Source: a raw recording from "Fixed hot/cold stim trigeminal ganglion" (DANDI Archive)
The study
Larval zebrafish are imaged by two-photon microscopy while flowing water is warmed and cooled in a fixed sequence, to study how neurons of the trigeminal ganglion (somatosensory neurons of the head) respond. The description also names the lateral hypothalamus.

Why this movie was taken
It is one of many routine recordings, several planes per fish, each with its own run; not chosen for what it shows. Fish 45, 6 days post fertilisation, nac -/-; Elavl3-H2B:GCaMP6s (nuclear, brighter as calcium rises). Plane index 3, aimed at the trigeminal ganglion; neighbouring brain and ganglia may be included, and nothing is labelled. The file name says "vglut", possibly a second label. Single panel, 0.434 µm pixels, 0-1073 s in 198 frames, each averaging 5.4 s, so brief events are blurred. Fixed contrast, no motion or bleaching correction; sideways or depth shifts can mimic activity. Water temperature (°C), roughly linear between points: 24.6 at 0 s, 18.7 at 79, 24.9 at 106, 24.0 at 137, 30.7 at 173, 28.7 at 195, 33.5 at 228, 31.7 at 319, 18.5 at 416, 18.0 at 499, 24.6 at 544, 25.2 at 627, 31.9 at 667-736, 25.5 at 808, 24.2 at 867, 18.4 at 922, 17.9 at 972, 28.4 at 1025, 25.3 at 1053, 30.9 at 1073.

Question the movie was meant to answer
Do any nuclei change brightness with water temperature, which ones, and when?

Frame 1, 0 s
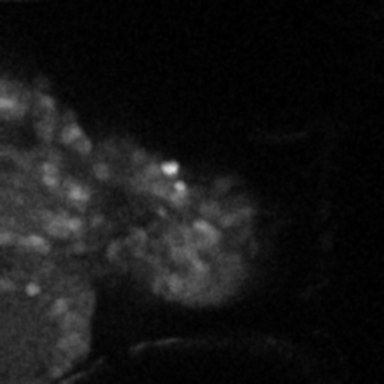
The movie probably shows the edge of the larval brain and, beside it, a lateral cluster of sensory neurons that likely includes the trigeminal ganglion, although neighbouring ganglia cannot be excluded. Trigeminal neurons send one axon branch into the skin of the head and another into the hindbrain. From other work, thermosensitive channels such as TRP channels in the skin endings convert heating or cooling into spikes, which the glutamatergic neurons pass to hindbrain circuits. Spikes let calcium into the cell body and nucleus, where H2B-GCaMP6s brightens and fades over seconds, so each nucleus gives a smoothed record of firing. The coming ramps ask which cells follow absolute temperature, which follow its rate of change, and whether warm and cold recruit different neurons.

At 24.6 °C, just before cooling, most ganglion nuclei are dim, consistent with low calcium. Two compact nuclei on the cluster's outer margin are much brighter, and several brain nuclei and a few deeper ganglion cells are moderately bright. The two could be firing tonically at this temperature, but strong reporter expression, an unhealthy calcium-loaded cell or the possible second label would look the same in a single frame. Whether they dim or brighten as the water cools to 18.7 °C will help separate these explanations.

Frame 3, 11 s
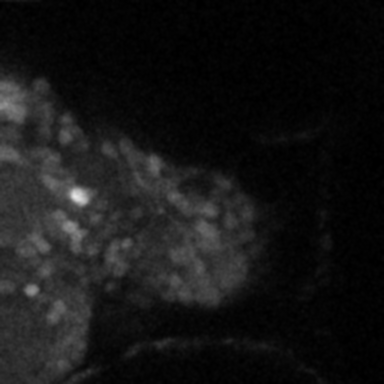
The tissue has probably shifted in depth, so little here can be read as neurons responding to cooling, which has barely begun (about 0.2 °C so far). The two bright nuclei on the cluster's outer margin are gone by 5 s, while neighbouring ganglion and brain cells are replaced by a different arrangement and a dark gap opens within the cluster by 11 s. Nuclear GCaMP6s typically takes several seconds to fade after firing stops, so such an abrupt loss fits cells leaving the plane better than silencing. The dimming test proposed earlier therefore cannot settle whether those two were tonically active.

One nucleus near the brain's lateral edge, beside the ganglion, brightens at 5 s and again by 11 s, becoming the brightest cell. It could be a brain neuron firing spontaneously, but it could equally be moving into focus; so little cooling makes a cold response unlikely. A response that returns with later cooling ramps, while its neighbours stay unchanged, would favour cold-driven activity.

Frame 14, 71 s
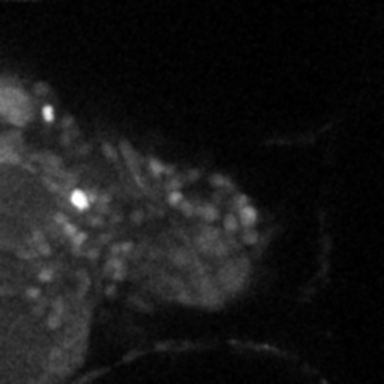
As the water falls below about 21 °C, a subset of the lateral cluster's neurons is probably being recruited by cold. Several nuclei along its outer rim and around the internal gap brighten, slightly at 54-60 s and mostly between 60 and 71 s (20.7 to 19.6 °C), while the broad inner mass stays dim. Tissue layout is fairly steady after 22 s, so activity explains this better than the earlier depth shift, though small drift remains possible. Cooling is slow until 29 s and then roughly constant, so onset some 25-30 s into the fast ramp suggests a threshold near 20-21 °C rather than a simple response to cooling rate; slow calcium build-up could also delay it. Teleosts lack TRPM8, the main mammalian cold sensor; zebrafish TRPA1 channels respond to cold as well as heat (PMC8857925), but the channel at work here is unknown.

The nucleus beside the ganglion brightens until about 33 s, then stays very bright, favouring sustained activity over a brief event. Another at the brain's edge appears by 49 s, near 22 °C, and keeps brightening. A compact nucleus between the narrowing toward the brain and the gap peaks at 44 s, near 22.5 °C, and fades, possibly firing spontaneously. Rewarming will test the rest.

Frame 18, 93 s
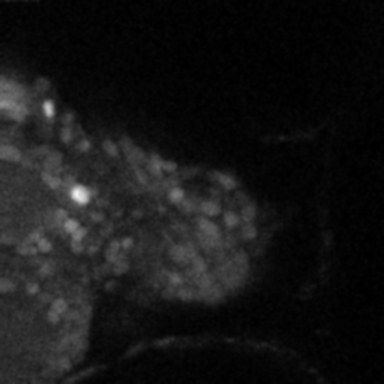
The cold-recruited neurons of the lateral cluster probably quieten as the water rewarms. Around the 18.7 °C minimum, nuclei along the outer rim stay bright to 82 s, and one of an adjacent pair on the rim brightens by 76 s. The outermost nuclei dim at 87 s, near 20.5 °C, whereas the pair holds until 87 s and fades by 93 s, near 22 °C. Such fading fits cold-driven firing ending and nuclear calcium clearing over seconds; the staggered timing could reflect different thresholds or clearance rates.

The nucleus beside the ganglion dims from about 87 s, and the one at the brain's edge holds until then before dropping by 93 s, so both may also be cold-driven. However, the tissue moves at the same time: the internal gap narrows, and inner-mass and brain nuclei become more distinct by 93 s. A depth shift could therefore explain part of the loss, and these newly distinct cells are not good evidence for warm activation. Repeating on later cooling ramps would be stronger evidence.

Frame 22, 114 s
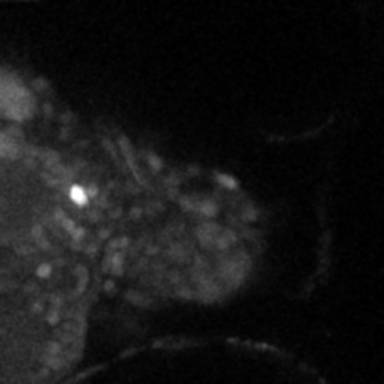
One neuron on the lateral cluster's outer rim, beside the internal gap, may be responding to rapid warming. Its nucleus is dim at 93 s, brightens sharply by 98 s, near 23 °C, stays bright through 109 s and fades partly by 114 s, after the ramp has levelled off near 25 °C. A phasic warming response would look like this, as would a spontaneous burst or a delayed offset response to cold. Most of the cluster stays dim, so this is not broad warm recruitment.

The nucleus beside the ganglion brightens again and is very bright by 109-114 s, so its earlier dimming now looks more like a focus change than the end of cold-driven firing. The brain-edge nucleus fades at 98 s and is nearly lost by 103 s, which still fits cold-driven activity ending. However, the gap and surrounding cells change shape again, so continuing depth drift could explain this loss and the brightening of a deeper brain nucleus by 109 s.

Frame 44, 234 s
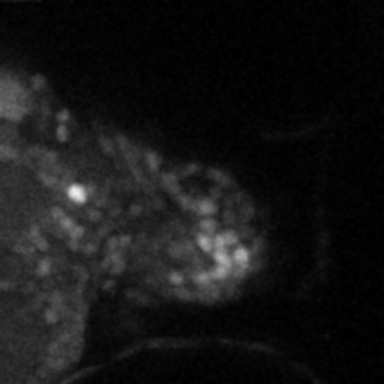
Heating is probably recruiting a group of neurons in the lateral cluster's inner mass, the part that stayed dim through cooling, and they fire together in short bursts instead of tracking temperature. A weak rise at 169-174 s, near 30.6 °C, is gone by 180 s, while the water is still about 30 °C. Stronger group events follow at 212, 223 and 234 s, each brighter than the last, yet the same packed nuclei are dim at 218 and 229 s, at 33 °C or above. All come above about 30 °C, so heat may permit firing while something else sets its timing. TRPV1, which shapes heat responses at 28-35 °C in young zebrafish (PMC8857925), is a plausible transducer. The layout jolts slightly between these frames, so fish movements could trigger bursts or move nuclei in and out of focus; but a larger shift at 153 s, near 28 °C, leaves the mass dim, so drift alone is a poor explanation.

The rim neuron suspected of a phasic warming response is brighter still at 136-142 s, at a nearly steady 24-25 °C, but dim at 153 s during faster warming; that reading now looks wrong. The nucleus beside the ganglion stays bright, with dips that accompany tissue shifts, so it does not track temperature clearly.

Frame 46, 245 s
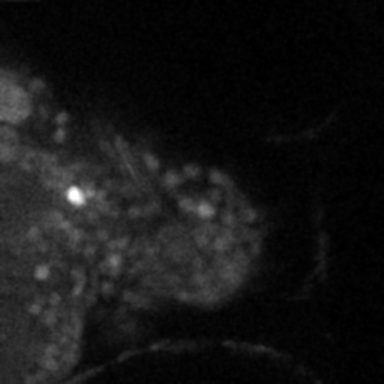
The third and largest burst of the lateral cluster's inner mass is ending while the water is still about 33 °C. Its packed nuclei have lost more than half of their extra brightness by 240 s, and by 245 s the mass is back at its resting glow. A fall of roughly 60% in 5 s followed by full recovery is what nuclear calcium clearing would give after firing stops abruptly. Because the two preceding bursts were also over within one 5 s frame, this looks like the end of an episode, not the slow adaptation of a warmth signal. Heat therefore does not hold these neurons active; refractoriness after each volley, or a transient trigger such as a movement, could end it.

Depth drift remains a partial alternative, because nuclei around the internal gap become more distinct, a fine fibre-like strand sharpens where the cluster narrows toward the brain, and brain nuclei rearrange.

The nucleus beside the ganglion and one bordering the gap stay bright, so the loss is not general dimming.

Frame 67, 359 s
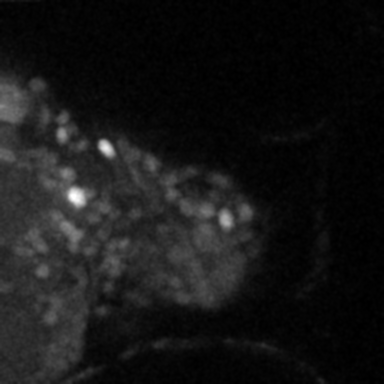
The inner-mass neurons keep firing in synchronous bursts while the water is hot but no longer warming. A packed patch of nuclei toward the mass's outer edge lights up together at 261 s, near 32 °C, is dark by 272 s, fires again at 289-294 s and returns more weakly at 316-321 s. The intervals lengthen to nearly 30 s and the last bursts shrink; none follows as the water cools below 31 °C. The surrounding layout barely changes, so shared activity is more convincing than drift. Heat that permits firing, with a common input or movement timing each volley, fits best, although trigeminal neurons also show strong spontaneous calcium transients in other recordings (PMC10423815).

As fast cooling proceeds, a different pair stands out. A nucleus beside the internal gap flashes at 267-272 s, is bright again by 316 s, just before cooling begins, and remains so; another where the cluster narrows toward the brain is faintly visible by 316-321 s, climbs from 343 s and is very bright by 359 s, near 26.5 °C. The second may sense cooling relative to recent warmth rather than absolute cold, but gap and brain nuclei also rearrange by 359 s, so refocusing could contribute. A companion of the persistently bright nucleus beside the ganglion also brightens from about 338 s; the bright nucleus itself still ignores temperature.

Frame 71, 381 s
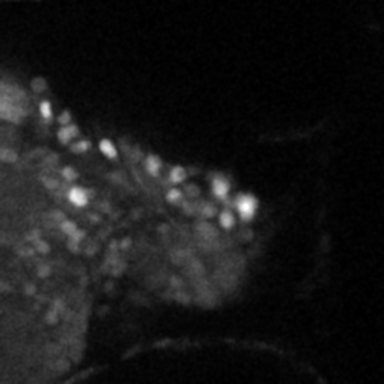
The cold-recruited population along the lateral cluster's outer rim is firing again, so this response returns with a second cooling ramp. The outermost rim nucleus is faint until 370 s, brightens at 376 s (about 24 °C) and is the brightest cell by 381 s (about 23 °C). Another on the rim beside the gap starts rising by 370 s, and two at the gap's brain-facing end follow by 376-381 s. The inner mass stays dim and the layout is mostly steady, so activity is the better explanation. A faint nucleus appearing inside the gap could be a further recruited cell or slight refocusing.

The absolute threshold of 20-21 °C proposed earlier now looks wrong. This ramp is about one and a half times as fast (0.16 against 0.11 °C per second) and starts from warmth, so the neurons probably weigh cooling rate or change from the adapted temperature.

The nucleus at the brain's edge switches on at 376-381 s. A cell in the same place brightened through the first cooling and faded on rewarming, so its link to cold now has a second instance. The narrowing-region nucleus stays bright, as does the earlier gap nucleus; because that cell came on before cooling began, cold cannot be its only driver.

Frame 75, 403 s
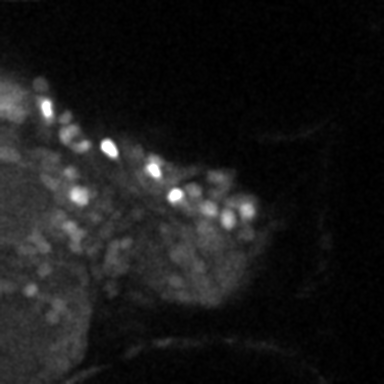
The cold-recruited neurons are splitting in behaviour as the water falls steadily from about 23 to 20 °C. One of the two at the gap's brain-facing end brightens strongly by 387-392 s and stays very bright, while the other is nearly lost by 392 s. The narrowing-region and brain-edge nuclei also keep brightening, and a compact cell between the narrowing and the gap climbs to very bright by 403 s. These fit sustained or late cold-driven firing. The gap nucleus that came on before cooling dips at 387-392 s and then rises again, so cold may add to whatever else drives it.

The outermost rim nucleus and the one beside the gap fade over 10-20 s from 381-387 s, possibly adapting although cooling continues. That pace is compatible with nuclear calcium clearing after a short burst, and brain and inner-mass layout stay steady. Altered shapes around the gap, and a smaller bright nucleus near the outer tip by 403 s, leave room for local refocusing. The inner mass shows no bursts in the cold.

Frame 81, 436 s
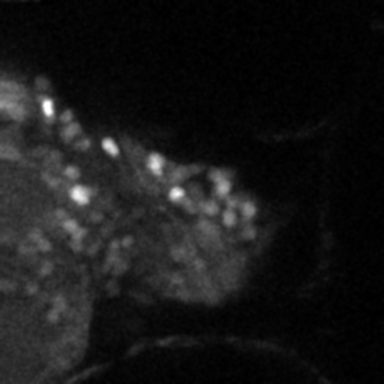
Several cold-responsive neurons are probably reducing their firing now that cooling has stopped, although the water stays near 18.4 °C. The narrowing-region nucleus and the one at the gap's brain-facing end remain very bright through 419 s, then dim gradually, most clearly by 430-436 s. A gradual decline under steady cold suits cells that weigh falling temperature or adapt within tens of seconds, with nuclear calcium clearing slowly afterwards; both are still well above their dim neighbours, so some sustained cold drive may remain. Display saturation could hide an earlier start to the decline.

The rim nucleus beside the gap brightens again between 409 and 419 s, as the water reaches its minimum, and starts to fade by 436 s. Brain and inner-mass layout hold steady meanwhile, so a second burst is likelier than refocusing, although local movement around the gap is possible. The nucleus inside the gap fades smoothly over tens of seconds, as an adapting cold cell would. The compact cell between narrowing and gap now looks like two overlapping nuclei: the one nearer the gap end dims, while its neighbour stays bright. The nucleus beside the ganglion stays steady and the brain-edge nucleus stays bright, arguing against general dimming.

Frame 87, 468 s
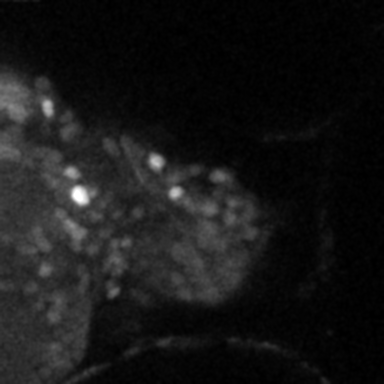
The cold-responsive neurons are separating into adapting and more sustained types while the water holds near 18.2-18.4 °C. The narrowing-region nucleus dims steadily from 436 s and by 458 s is close to its neighbours' level, but its outline remains in the same place, so falling activity explains this better than the cell leaving focus. It probably reports cooling itself, with firing adapting and nuclear calcium clearing over tens of seconds.

The nucleus at the gap's brain-facing end loses only part of its signal, mostly by 458 s, then holds, and the compact nucleus between narrowing and gap also stays bright; both may carry a steady cold signal. Several rim nuclei fade gradually, and the brain-edge nucleus dims by 463-468 s, so its cold response may be adapting later.

The nucleus beside the ganglion stays very bright, arguing against general dimming. However, the fibre-like strand sharpens and a small nucleus emerges beside the brain, so slow drift could contribute, especially at the rim.

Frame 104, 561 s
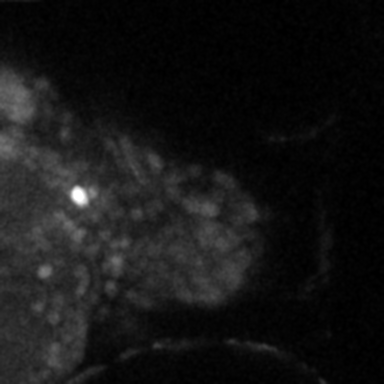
The neurons that stayed active through the cold hold switch off as the water rewarms. The nucleus at the gap's brain-facing end, the compact one between narrowing and gap, and the brain-edge nucleus are still bright at 485 s, near 18.1 °C. The gap-end and brain-edge cells slip slowly until 501 s, then drop steeply and are almost lost by 512 s, near 19 °C, while the compact cell fades through 19-21 °C and is faint by 523 s. A dimmer companion of the persistently bright nucleus beside the ganglion holds until 517 s and is gone by 534 s. Both support a maintained cold signal, and the stagger could reflect different thresholds or calcium clearance. The brain-edge cell's suggested late adaptation now looks doubtful, because it recovered by 474 s, held to 485 s and dropped mainly with warming.

An outer-rim nucleus brightens modestly from 490 s, before warming starts, peaks at 501-507 s and fades by 523 s, so it is not a response to warming; late cold firing or a spontaneous burst is likelier. The strand and the compact cell's faint outline persist, so drift alone is unlikely, although the gap changes shape. The persistently bright nucleus still ignores temperature, and the inner mass shows no group activation by 24.7 °C.

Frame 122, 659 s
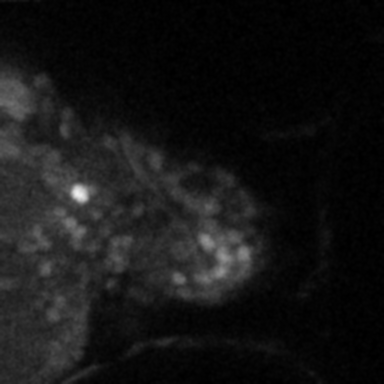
Heat is recruiting the lateral cluster's inner-mass neurons again, strengthening the case that they are warmth-dependent. Through the plateau near 25 °C they stay quiet, without a single group burst, and they are still dim at 643-648 s, as the water passes 28-29 °C. By 659 s, near 31 °C, an arc of packed nuclei toward the mass's outer edge is bright, with a separate nucleus nearer the brain. The first heating brought this region up at a similar temperature, and every earlier burst also came above 30 °C, so heat may permit firing while another factor sets its timing. The hold near 31.9 °C should help separate level from rate.

The cold-responsive gap-end and compact nuclei remain dim, suggesting largely separate warm and cold populations. One rim nucleus brightens only at 594-599 s, probably spontaneously.

The tissue shifts by 659 s: the gap widens, brain nuclei rearrange and the persistent nucleus dims slightly. Drift may therefore alter which heated cells are visible, but is unlikely to explain the whole arc.

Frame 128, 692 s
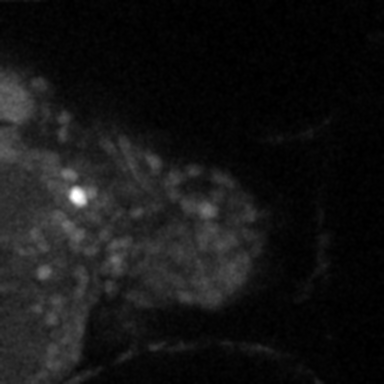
The heated inner-mass neurons have fired one transient burst, so warmth alone does not keep them active. Their arc dims by 664 s, near 31.6 °C while the water is still warming slightly, is almost gone by 670 s, and stays dim to 692 s at a steady 31.9 °C. Calcium must therefore fall as heating ends, through rapid adaptation, inhibition of channels or firing, or because each volley is self-limiting or triggered by something else, such as a movement. The bursts of the first heating ended just as fast and recurred after 10-30 s, so this silence does not show that the cells have adapted for good. The gap and neighbouring cells keep roughly their places, so activity looks likelier than drift, although nuclear outlines in the mass blur and some refocusing remains possible.

A nucleus bordering the gap toward the inner mass brightens modestly from 675 s and is still rising at 692 s. A slower, sustained warm response is possible, but a nucleus in the same place was brighter in the cold around 400 s, so this cell cannot be called warm-specific. A nucleus beside the persistent one appears by 675 s, as it did at 261 s, either firing or drifting into focus. Cooling after 736 s should test both.

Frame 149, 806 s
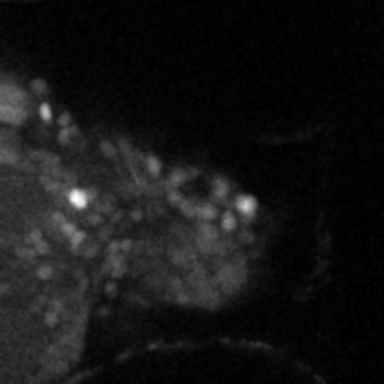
The inner-mass neurons resume synchronous bursting during the steady warm hold, and rim neurons join as cooling begins. The whole packed patch lights at 697-703 s, again at 714-719 s, and at 741 s just after cooling starts; each burst is over within about 10 s and the surrounding layout stays in place. Constant 31.9 °C thus suffices to permit volleys without setting their timing. Only one or two of these nuclei flash at 768-773 s, near 29.5 °C, and none after, as if drive is lost below about 30 °C.

Cooling then appears to recruit the outer-rim neurons for a third time, but one after another and mostly briefly. The rim nucleus beside the gap brightens by 768 s (about 30 °C) and fades by 784 s, when a more outer cell lights. By 806 s, near 25.7 °C, that cell is dim and the outermost rim nucleus is the brightest of the group, while the brain-edge nucleus has switched on by 801 s. Firing well above 25 °C supports sensing relative cooling rather than absolute cold, although spontaneous bursts or local refocusing could contribute.

The gap nucleus is bright by 730 s during the warm hold and persists, so cooling did not start it. The gap-bordering warm candidate barely dims, so it does not follow cooling.

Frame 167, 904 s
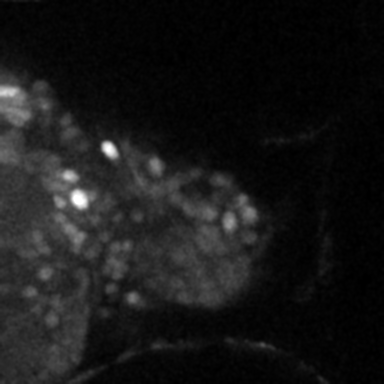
Renewed cooling is recruiting cold-responsive neurons again, after the previous cohort quietened on the plateau. The brain-edge nucleus stays bright through 839 s, near 24.8 °C, but is lost by 850 s, and the outermost rim nucleus fades between 822 and 839 s. Depth drift may hasten both losses, but the layout largely returns by 871 s without their bright signal, so falling activity is likelier; both fit cells that respond to cooling and adapt once it slows.

As fast cooling resumes after 867 s, the compact nucleus between narrowing and gap gives a brief burst at 871-882 s, peaking near 23 °C, much as it did at 44 s on the first ramp near 22.5 °C. This may be a response to the onset of cooling. The nucleus where the cluster narrows toward the brain brightens by 888 s (about 22 °C) and is very bright by 904 s (about 20 °C). A nucleus beside the persistent one follows the same course, and another next to it and a brain patch brighten by 899 s, perhaps relaying cold input. Rim nuclei recover only modestly and the gap-end cell remains dim, so recruitment varies between ramps. The inner mass stays quiet.

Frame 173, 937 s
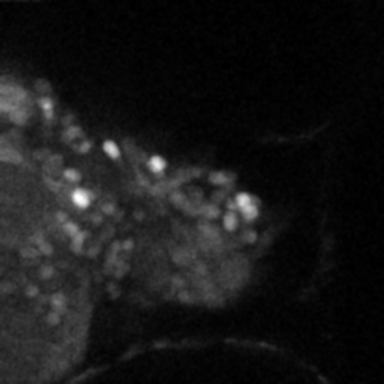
The cold-responsive neurons repeat their order as the water falls from about 20 to 18.3 °C. The compact nucleus between narrowing and gap, moderate at 904 s, becomes very bright by 915 s and holds through 931 s, well after cooling has nearly stopped. It emerged near 20-21 °C on the earlier ramp and lasted through that hold, so it probably signals cold level. The narrowing-region nucleus instead stays very bright until about 920 s, then dims modestly, again fitting a response to falling temperature that adapts.

Two adjacent outer-rim nuclei climb gradually and are brightest at 931-937 s, so their recovery was late rather than merely modest. Late recruitment or slow calcium build-up could explain this. A faint nucleus inside the gap peaks at 931 s, as one in the same place did on the previous cooling; it may be a weak cold cell, or focus may shift in the same way each time the water cools.

The brain patch fades by 910 s while cooling continues, weakening the proposed cold relay. The inner mass and gap-end cell stay dim, and the persistent nucleus stays bright.

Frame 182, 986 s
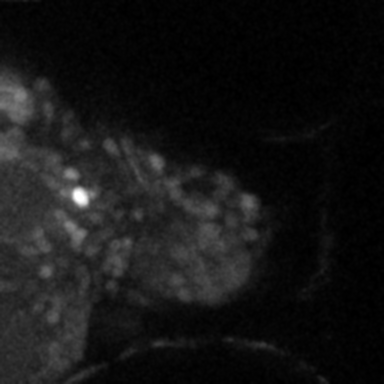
The cold-responsive neurons of the lateral cluster shut down together as the water turns from cold to warm. The compact nucleus between narrowing and gap stays very bright through most of the hold near 18 °C, strongest at 953-959 s, slips from 964 s, then dims steeply by 980 s (about 19 °C) and is weak by 986 s (about 21 °C). It had emerged at a similar temperature during cooling, which supports a cold-level signal. On the earlier rewarming, half as fast, it faded over the same 19-21 °C range, so level matters more than warming rate; its small decline before warming suggests slow adaptation as well.

The narrowing-region nucleus dims by 948-964 s, recovers at 970-975 s, then fades with warming, so its adaptation was incomplete or interrupted by a fresh burst. The outer-rim pair declines gradually during the hold, consistent with adaptation, then drops further. A brain-edge nucleus, clearest at 970-980 s, is also nearly lost by 986 s.

The strand sharpens at 986 s, so slight refocusing may exaggerate the losses, but faint outlines remain in place and the persistent nucleus stays bright. The inner mass remains quiet.

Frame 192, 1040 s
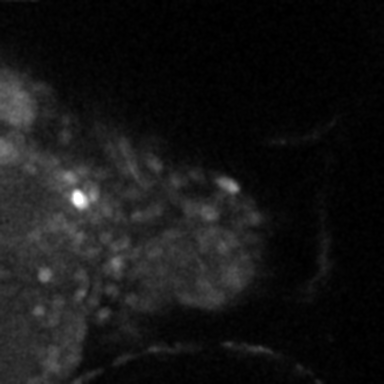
The lateral cluster's cold-responsive neurons finish switching off during fast warming: the outer-rim pair and narrowing-region nucleus fade into the background between 991 and 1002 s, from 23 to about 26 °C, while the surrounding layout is preserved apart from a small sideways slide. That fits cold-driven firing ending and nuclear calcium clearing.

The inner-mass neurons stay dim all the way to the 28.4 °C peak at 1025 s. This warming is faster than the ramps that preceded their group bursts, so rate alone does not drive them; a level near 30 °C is probably also needed, as suggested before. A nucleus beside the persistent one brightens at 1019-1024 s, near 28.3 °C. It also lit in cold water, so it has no single preferred temperature.

As cooling resumes, an outer-rim nucleus beside the gap is dim at 1029 s but bright at 1040 s, near 26.7 °C. A rim cell there also lit early in cooling from warmth after 736 s, so it may sense relative cooling. However, from 1035 s the gap narrows, brain nuclei rearrange and another companion appears beside the persistent nucleus, so a depth shift, perhaps from a fish movement, could equally have brought it into focus.

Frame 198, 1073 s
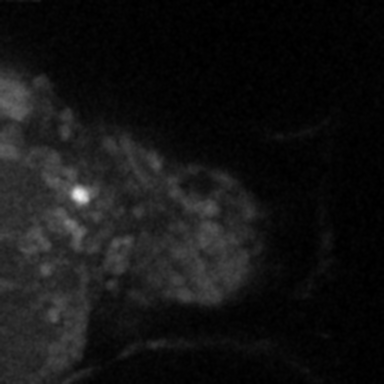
The lateral cluster's rim neuron beside the gap probably fired a brief burst early in cooling. Its nucleus weakens slightly by 1046 s, is faint by 1051 s (about 25.5 °C) and blends into the rim by 1057 s. The layout that appeared just before the burst persists while it fades, and most of the fade precedes rewarming, so adaptation or a spontaneous burst now explains it better than the depth shift I raised earlier. A nucleus beside the persistent one brightens at 1051-1057 s, around the 25.3 °C minimum, and fades by 1068 s with warming. Modest cooling could drive it, but it also brightened at a steady 28 °C some 30 s earlier, so spontaneous firing is at least as likely.

The inner mass shows no group burst by 30.9 °C, only slightly clearer nuclei. It has been above 30 °C for just a few seconds, so slow nuclear calcium could hide an onset at the recording's end. The gap widens, brain nuclei rearrange and the persistent nucleus dims from 1068 s, much as at 659 s. That such a shift occurs here without a bright arc suggests drift alone did not produce the earlier one.

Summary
The lateral cluster, probably including the trigeminal ganglion, carries temperature information from skin endings toward the hindbrain. Nuclear GCaMP6s records its firing with seconds of lag. Two largely separate groups of neurons appear to respond.

Cooling recruits neurons in the outer rim, around the internal gap and where the cluster narrows toward the brain, at 54-87, 349-436, 768-828 and 871-959 s. Some dim while the water is still cold, as adapting cells would. A compact nucleus between narrowing and gap stays bright through most of both long cold holds, then fades at 19-21 °C on each rewarming (by 523 and 986 s).

Above about 30 °C, the inner mass fires in synchronous bursts that end within about 10 s: weakly at 169-174 s, then at 212, 223, 234, 261, 289-294 and 316-321 s, and again at 659-664, 697-703, 714-719 and 741 s. Only one or two nuclei flash at 768-773 s, near 29.5 °C. Most bursts came at steady heat, so heat permits firing rather than timing it. The bright nucleus beside the ganglion shows no clear relation to temperature, though saturation hides small changes. Depth drift recurs throughout.

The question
Yes, for two groups. Cold: rim, narrowing-region and compact nuclei brighten on repeated cooling ramps and fade during the hold or on rewarming. A brain-edge nucleus does so on all four. Tissue depth also follows temperature, so repetition alone does not exclude drift; single nuclei changing beside steady neighbours, each with its own time course, argue for activity.

Warm: full inner-mass bursts occur only above about 30 °C, in both hot periods, and never on the 25 °C plateau, in the cold holds or at 28.4 °C. In another plane of the same fish, the same region also bursts mainly in the heat, and the rim again brightens in the cold. The bursts do not track temperature. Exact thresholds, cell identities and latencies cannot be settled without motion correction and more repeats.

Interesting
1. Cold-responsive neurons sit mainly in the rim and narrowing, and heat-associated ones in the inner mass. This could be a thermal map, or two adjacent ganglia; the anterior lateral line ganglion lies close to the trigeminal (PMC10423815). I am fairly confident of the separation in this fish, but not of its cause. Volumetric imaging with a trigeminal marker in several fish would test it.

2. Cold cells differ in timing: the narrowing-region cell adapts during holds, the compact cell largely persists, and rim cells can fire near 30 °C when cooling from warmth. The population may report both cold level and relative change. I am moderately confident. Varying cooling rate and starting temperature independently would test this, and mutating candidate channels could identify the transducer, since teleosts lack TRPM8 (PMC8857925).

3. Inner-mass neurons burst together every 10-40 s while hot. Shared input, escape movements, water-flow signals or heat-raised excitability could synchronise them. My confidence in the cause is low. Faster imaging with tail tracking, TRPV1 mutants, and heating without changes in flow would separate these.

